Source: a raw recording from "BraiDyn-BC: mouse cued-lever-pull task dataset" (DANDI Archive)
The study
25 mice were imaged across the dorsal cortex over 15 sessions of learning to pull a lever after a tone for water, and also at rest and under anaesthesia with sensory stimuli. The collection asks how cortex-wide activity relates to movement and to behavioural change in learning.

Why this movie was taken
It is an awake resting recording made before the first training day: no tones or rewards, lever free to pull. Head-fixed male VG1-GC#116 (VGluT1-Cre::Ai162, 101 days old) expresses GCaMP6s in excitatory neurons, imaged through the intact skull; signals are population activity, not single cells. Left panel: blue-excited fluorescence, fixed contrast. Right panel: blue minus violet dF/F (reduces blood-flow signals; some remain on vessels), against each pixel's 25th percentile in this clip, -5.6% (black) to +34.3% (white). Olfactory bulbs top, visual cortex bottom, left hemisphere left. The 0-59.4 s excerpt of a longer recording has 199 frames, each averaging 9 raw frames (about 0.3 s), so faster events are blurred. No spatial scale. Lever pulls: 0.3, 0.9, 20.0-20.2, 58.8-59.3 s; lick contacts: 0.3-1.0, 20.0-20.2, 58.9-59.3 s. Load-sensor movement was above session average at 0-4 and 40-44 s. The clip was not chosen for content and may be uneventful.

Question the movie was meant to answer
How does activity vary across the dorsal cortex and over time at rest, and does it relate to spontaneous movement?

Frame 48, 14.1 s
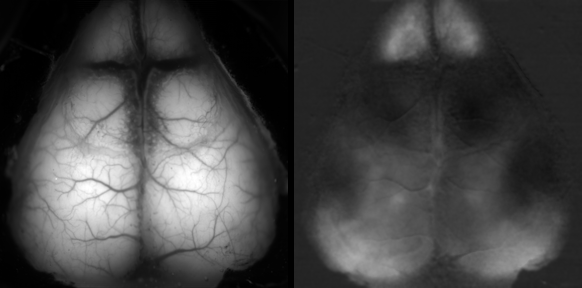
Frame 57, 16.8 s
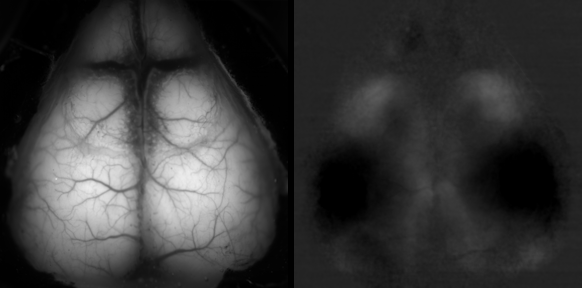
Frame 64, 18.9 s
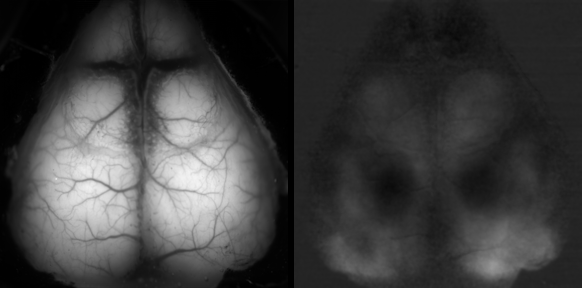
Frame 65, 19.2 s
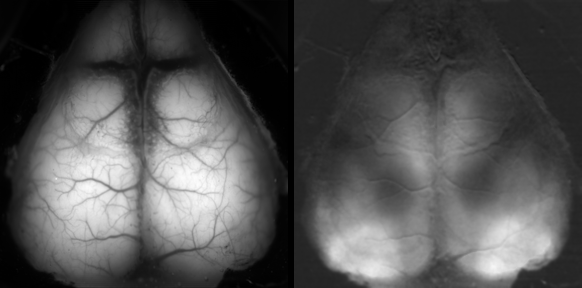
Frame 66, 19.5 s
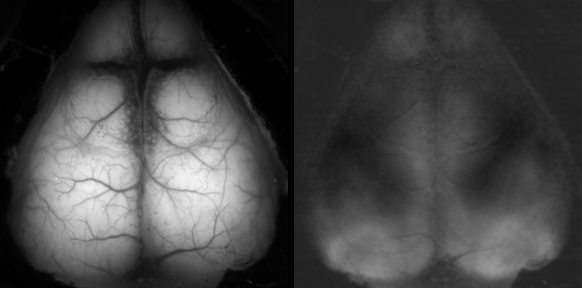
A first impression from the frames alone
Visual cortex seems to be recruited in two different network modes, with limb/trunk cortex and the bulbs switching sign. Frames: at 2.1, 14.1 and 42.3 s visual activity, most evident posterolaterally, comes with raised bulbs and raised limb/trunk or parietal cortex while frontal cortex stays low. At 19.2 and 31.2 s an equal or stronger visual burst comes with strips beside the midline (probably medial motor and retrosplenial), a relative trough in limb/trunk cortex and low bulbs. The notes describe both patterns but treat bulb dissociation and visual bursts separately. Inference: these are two drives reaching the same visual territory, one tied to body movement or sniffing, the other perhaps an internal, eye-movement or brief arousal event through the retrosplenial-cingulate-visual network. The 58.8 to 59.4 s episode starts like the first mode and moves toward broad frontal and visual recruitment, so the modes may be able to follow one another. With few events, the two modes could also be ends of a continuum.

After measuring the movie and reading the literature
Visual cortex joins two different brain-wide activity patterns
In one resting mouse, 10 strong visual-cortex peaks in a minute fell into 3 slow ones shared with limb cortex and the smell centres and 7 brief ones in which those regions largely did not join; similar brief ones recurred in the same mouse three weeks later, but what causes them is untested.

What is missing comes first. No eye, face or breathing data exist for this recording, the clip is one minute at 0.3 s per frame, and there is no GFP control. Whether the two forms are discrete, and what drives them, cannot be settled here.

Ten strong visual peaks were classed: three slow and seven fast. The slow ones (3.6, 14.4, 42.6 s) last about 3 s; limb/trunk cortex and the olfactory bulbs are raised with them while lateral frontal cortex stays near baseline. Two of three fall in high-load periods. Limb cortex (r 0.73-0.94) and bulbs (0.48-0.85) follow the load sensor in all four other awake movies. This is ordinary movement physiology, with published parallels, though visual cortex itself follows load weakly here (0.33).

The fast ones reach 14-26% in visual cortex, usually with a strip beside the midline, and six of seven last under a second. Maps outside visual cortex split 3/7, also in blue-only data. But I assigned classes after looking, k-means was told to find two groups, the classes touch, a weak peak at 22.5 s is intermediate, and the 59 s episode mixes both. A continuum remains possible.

One part of the claim fails. Limb cortex and bulbs do not switch sign: limb still rises in five of seven fast bursts, and the bulbs fall slightly in four. They are left out, not reversed.

Averaging can blur a sequence or several quick events into one, and the excerpt fixes the baseline; neither would create bilateral bursts. The baseline could create an absolute limb trough, which is why event-locked changes are used. An image shift of 0.1-0.2 pixel tracks visual activity, but brightness alone predicts it (r=-0.93), so it is probably registration bias.

The fast map returned in the same mouse 21 days later, in nine of nine peaks chosen for brevity. None of the three other mice shows the full form, so the claim is limited to one animal. In that task clip seven of nine bursts preceded a lever-pull bout by 0.1-1.1 s (0.30 expected, p=0.003). At rest one of seven did, and only seven of nineteen bouts had a preceding burst. This is a post hoc lead.

Nearest opened paper: brief 5 Hz visual-retrosplenial bouts. Epileptiform events are typically absent in visual cortex, and the authors report none. What is left as new is the within-mouse contrast of the two forms, in a limited search.

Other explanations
1. One continuum of arousal/movement strength. For: classes touch, an intermediate peak at 22.5 s, mixed 59 s event. Against: the large fast bursts lack proportional limb and bulb rise; durations differ. 40%. Needed test (all peaks of the 10-min session at 30 Hz): not possible here.
2. Blink, saccade, face twitch or visual input as the drive of B. For: bilateral visual activation; 2-s load means miss twitches, and some task bursts fall in bins with load 0.8-1.0. Against: imaging in darkness; nothing direct. Needs eye/face video; none exists for the main recording. 30%.
3. V1-retrosplenial bouts near 5 Hz blurred to one transient (PMC12894671, median 540 ms). Needs faster frames. 20%.
4. Epileptiform GCaMP-line events (PMC5604087). For: brief, large, bilateral, stereotyped, 7 in 60 s. Against: those are usually anterolateral and typically absent or weaker in visual cortex; authors report none (Fig. S2, not viewable). Needs width/prominence at 30 Hz or LFP; not possible. 10%.
5. Ripple-linked activity. Against: retrosplenial voltage deactivation around awake ripples (PMC9876570). Needs hippocampal recording. 8%.
6. Motion, blood or display artefact. Against: blue-only gives the same split; shift explained by brightness. No GFP control exists. 5%.
Rivals 2-5 are causes of B and are not exclusive.

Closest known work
NEAREST, opened: PMC12894671 (passages): spontaneous and evoked 5 Hz bouts in V1; the co-occurring retrosplenial bouts were shown for evoked ones in the Results, and for both in the abstract; awake mice, voltage imaging, median 540 ms. Same: brief, spontaneous, visual + retrosplenial. Differs: oscillation not resolvable here; bouts seen only in V1 and retrosplenial cortex there, while medial frontal joins here. LEFT AS NEW: only the within-mouse contrast with a slow limb+bulb visual event, and the post hoc timing before pulls.
PMC5883328, opened (passages): running correlates positively with limb motor and auditory cortex, negatively with barrel, weakly with V1: resembles the slow form; no bulbs, no fast class.
PMC9671502, opened (passages): activity predicts self-initiated lever pulls; visual cortex decodes closest to the pull. Discrete visual bursts not described in the passages read.
PMC5604087, opened (passages): epileptiform events, typically absent in visual cortex.
PMC9876570, opened (passages): awake ripples, retrosplenial deactivation.
PMC11136495, PMC10120783: not opened, search abstracts only.

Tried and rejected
Head movement as the cause: a uniform subpixel shift tracks visual activity, but a brightness-only simulation predicts it (r=-0.93), so the shift is not evidence of movement, nor does it exclude a twitch. Blood-correction artefact: rejected by blue-only clustering. Literal sign flip of limb and bulb: rejected. The first automatic baseline was unusable for frame 13 (baseline equalled the peak), so slow events were given hand-set baseline frames; for frame 13 that baseline (0.9 s) already contained raised bulb and limb, so its blue-only bulb change is -1.4 and limb +0.6, unlike the other two slow events. Fast events fall by about half or more in 1-2 frames, faster than the anaesthetised movie's waves. A search on 3-5 Hz V1 oscillations was refused, no searches left.

